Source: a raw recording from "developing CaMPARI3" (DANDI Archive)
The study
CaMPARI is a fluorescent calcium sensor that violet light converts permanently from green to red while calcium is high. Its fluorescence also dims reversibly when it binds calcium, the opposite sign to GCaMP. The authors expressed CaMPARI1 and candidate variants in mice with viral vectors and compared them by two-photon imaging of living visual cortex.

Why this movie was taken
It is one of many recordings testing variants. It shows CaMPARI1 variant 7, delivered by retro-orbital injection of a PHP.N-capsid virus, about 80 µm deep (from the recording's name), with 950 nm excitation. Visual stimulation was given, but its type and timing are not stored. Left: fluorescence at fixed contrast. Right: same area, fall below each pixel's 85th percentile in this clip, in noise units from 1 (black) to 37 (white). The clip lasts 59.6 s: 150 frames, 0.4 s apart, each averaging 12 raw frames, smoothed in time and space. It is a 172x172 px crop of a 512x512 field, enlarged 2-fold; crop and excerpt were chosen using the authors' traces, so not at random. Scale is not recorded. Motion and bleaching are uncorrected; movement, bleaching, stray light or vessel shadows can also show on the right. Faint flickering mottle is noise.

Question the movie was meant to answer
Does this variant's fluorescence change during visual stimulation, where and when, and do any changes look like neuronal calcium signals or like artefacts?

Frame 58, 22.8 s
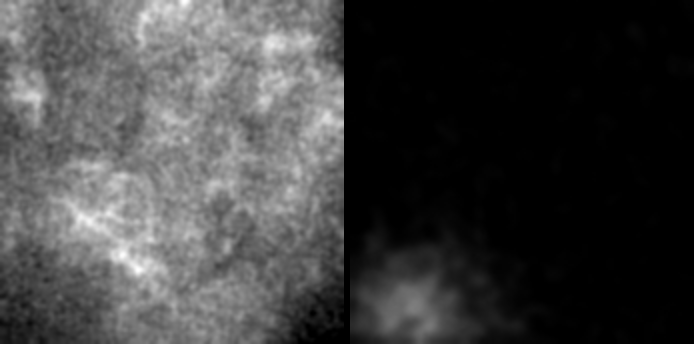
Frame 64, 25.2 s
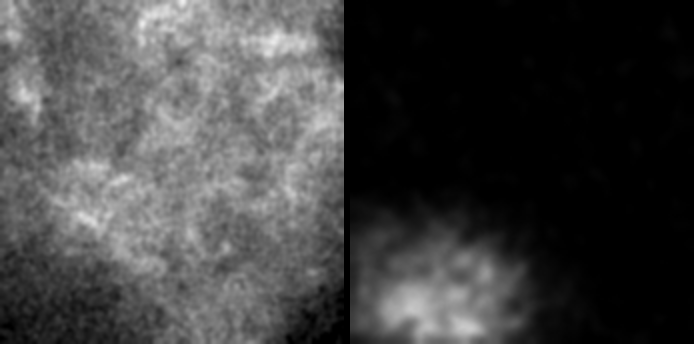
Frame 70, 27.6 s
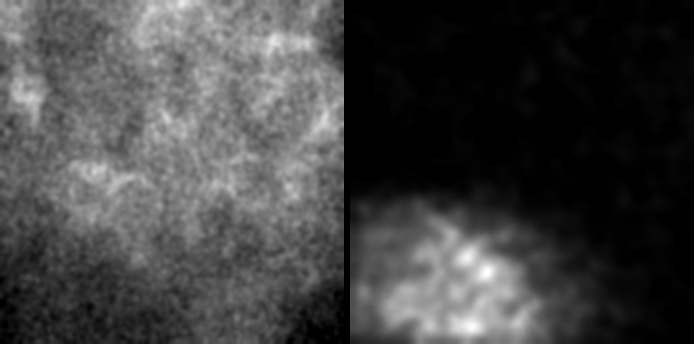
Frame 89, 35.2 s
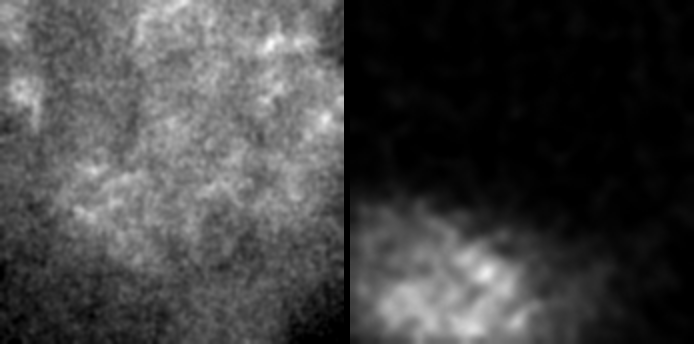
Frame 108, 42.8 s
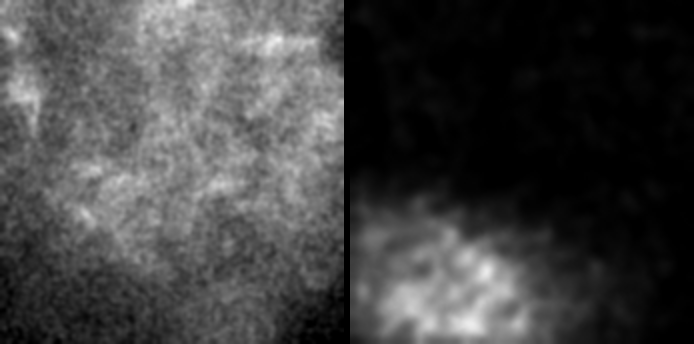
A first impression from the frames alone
A soft-edged loss of fluorescence advances into the field, stops, and never recovers. Seen: haze and bright fibres dim together from about 20.4 s, the front advances until about 28 s, and it then holds to 59.6 s with no substantial return. Known: calcium should dim this sensor and brightness should return as calcium is cleared. Inference: an advance followed by a fixed boundary suits something that moves and then lodges. Candidates beyond displaced tissue are an air bubble or receding water in the immersion layer, fluid or a small bleed under the window, or a surface vessel that dilated and stayed wide. A pathological local calcium overload has the right sign and is the biological reading worth excluding.

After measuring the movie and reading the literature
A lasting shadow that shifts the brain image
In one recording of mouse visual cortex a dark patch spread over one corner in two steps lasting about seven seconds and then stayed, while the picture beside it shifted a few pixels outward, which looks like a physical or optical disturbance of unknown cause rather than nerve-cell calcium activity.

The deciding tests could not be run: there is no full field, surface image, vessel label, z-stack or later raw frame, so the cause is not identified. What follows is one event in one of six movies.

CaMPARI dims when calcium rises, so a dark patch spreading through cortex could be a calcium wave. The patch is real: fluorescence at the lower left falls from about 20.8 s, the loss covers about 4,800 pixels by 27-28 s, and it lasts to the end while the upper field hardly changes. The advance has two steps: 32 px by 22.0 s, a near pause to 24.0 s, then 69 px by 27.6 s.

In the first step detail is what dimming in place plus noise predicts, in three of three zones. That suits a shadow, but on its own would also suit calcium. In the second step detail beside the bright pair changes beyond smooth dimming (r 0.51-0.55 against 0.93) and the image shifts outward. Of 48 overlapping sites in a ring around the dark core, 43 could be matched and all 43 moved outward, by about 2 px; direction survived nine analysis settings and both late halves. Computer-dimmed early frames gave at most 0.3 px. The whole field moved about 1.4 px at the same time.

Against my reading: the core itself is too dim to track, near-border matches are only 0.6-0.7, the shift follows the first dimming rather than starting it, and no simple source law fits well. The published CaMPARI1 response near -0.1 is a visual response, not a ceiling. Still, a halted front, 30 s without recovery and an image shift make calcium unlikely, about 3%.

None of five other movies shows a lasting local loss; in one of them, from the same mouse, shift was too noisy to measure.

The nearest opened paper, on induced microhaemorrhage (PMC3197572), shows a dark core that grows, stops and pushes dendrites aside. The size does not fit an in-plane bleed: with cell bodies as a rough ruler the push is about 2-3 micrometres against a dark zone at least 50 wide. I infer dimming mostly in place, by blood, a swollen vessel, fluid or air at the window, or buckling out of focus. A light-bending object could fake the shift without moving tissue.

Averaging 12 frames and smoothing 0.4 s cannot create a local change lasting 30 s; the right panel's percentile baseline was not used. Excerpting matters: crop and clip were chosen for the clearest dip, so frequency cannot be inferred, the patch is cut by the edge, and later recovery is unknown.

The observation holds. Obstruction or movement is supported as a class; which one is open. The record does not mention it.

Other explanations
1. Bleed or engorged vessel (35%). For: blood absorbs light; induced microhaemorrhages grow in seconds, stop and push processes outward (PMC3197572). Against: no vessel or rupture seen; shift far too small for an in-plane bleed filling the dark zone; two steps, not one.

2. Fluid, air or debris acting as shadow and lens (30%). For: smooth dimming, step-and-lodge, apparent shift without tissue moving. Against: an occluder high in the immersion water should blur wider than a 41 px edge (geometric inference, NA and scale unknown).

3. Local buckling or tilt out of the plane (30%). For: simultaneous bulk shift; detail near the border changes after step 2 (r 0.51-0.55 against split-half 0.93) and a thin line appears. Against: the upper field keeps its detail (r 0.96); step 1 fits plain dimming.

4. Calcium overload or spreading depolarization (about 3%). For: right sign, several seconds, and step 1 alone, being dimming in place, cannot exclude it. Against: the front halts, no recovery in 30 s, and the image shifts; cell swelling could in principle shift tissue too. CaMPARI1 visual responses have a median near -0.1, but that is not the sensor's limit.

5. Bleaching, detector or display (below 2%). Against: local, abrupt, two-step.

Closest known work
Nearest: PMC3197572 (passages opened), laser-induced cortical microhaemorrhage. Same: dark region grows in seconds and stops, processes displaced outward, some lose fluorescence. Differs: deliberate rupture, labelled plasma, core 78 um within 3 s. Left as new here: at most an unprovoked, unidentified event in a CaMPARI recording, two-step with a small shift.

PMC3665593 (passages opened): induced red-cell core obstructs imaging and nearby calcium responses fall; later time scale.

PMC12119086 (passages opened): vessel dilation lowers apparent two-photon fluorescence of activity-independent GFP; no lasting local loss with displacement in the passages read.

PMC9871923 (passages opened): CaMPARI1 dims to gratings at 950 nm, median about -0.105, in neurons.

PMC6202339 (searched inside for dimming, no match).

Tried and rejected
My first reading that rec_15979938 also moves was wrong: its early null scatters equally. Smooth shadow alone: fits step 1 in all three zones, fails near the pair after step 2. Brightness gradient faking the shift: synthetic at most 0.29 px. Dependence on offset, smoothing, centre or one time window: direction stable, size 1.7-2.7 px. Whole-field defocus: rejected, top r 0.96. Simple source law: 1/r and 1/r^2 cut the cost only from 105.9 to 76.8 and 67.7, so no law is claimed. Core detail after step 2: post split-half 0.19, so shift in the core cannot be tested.

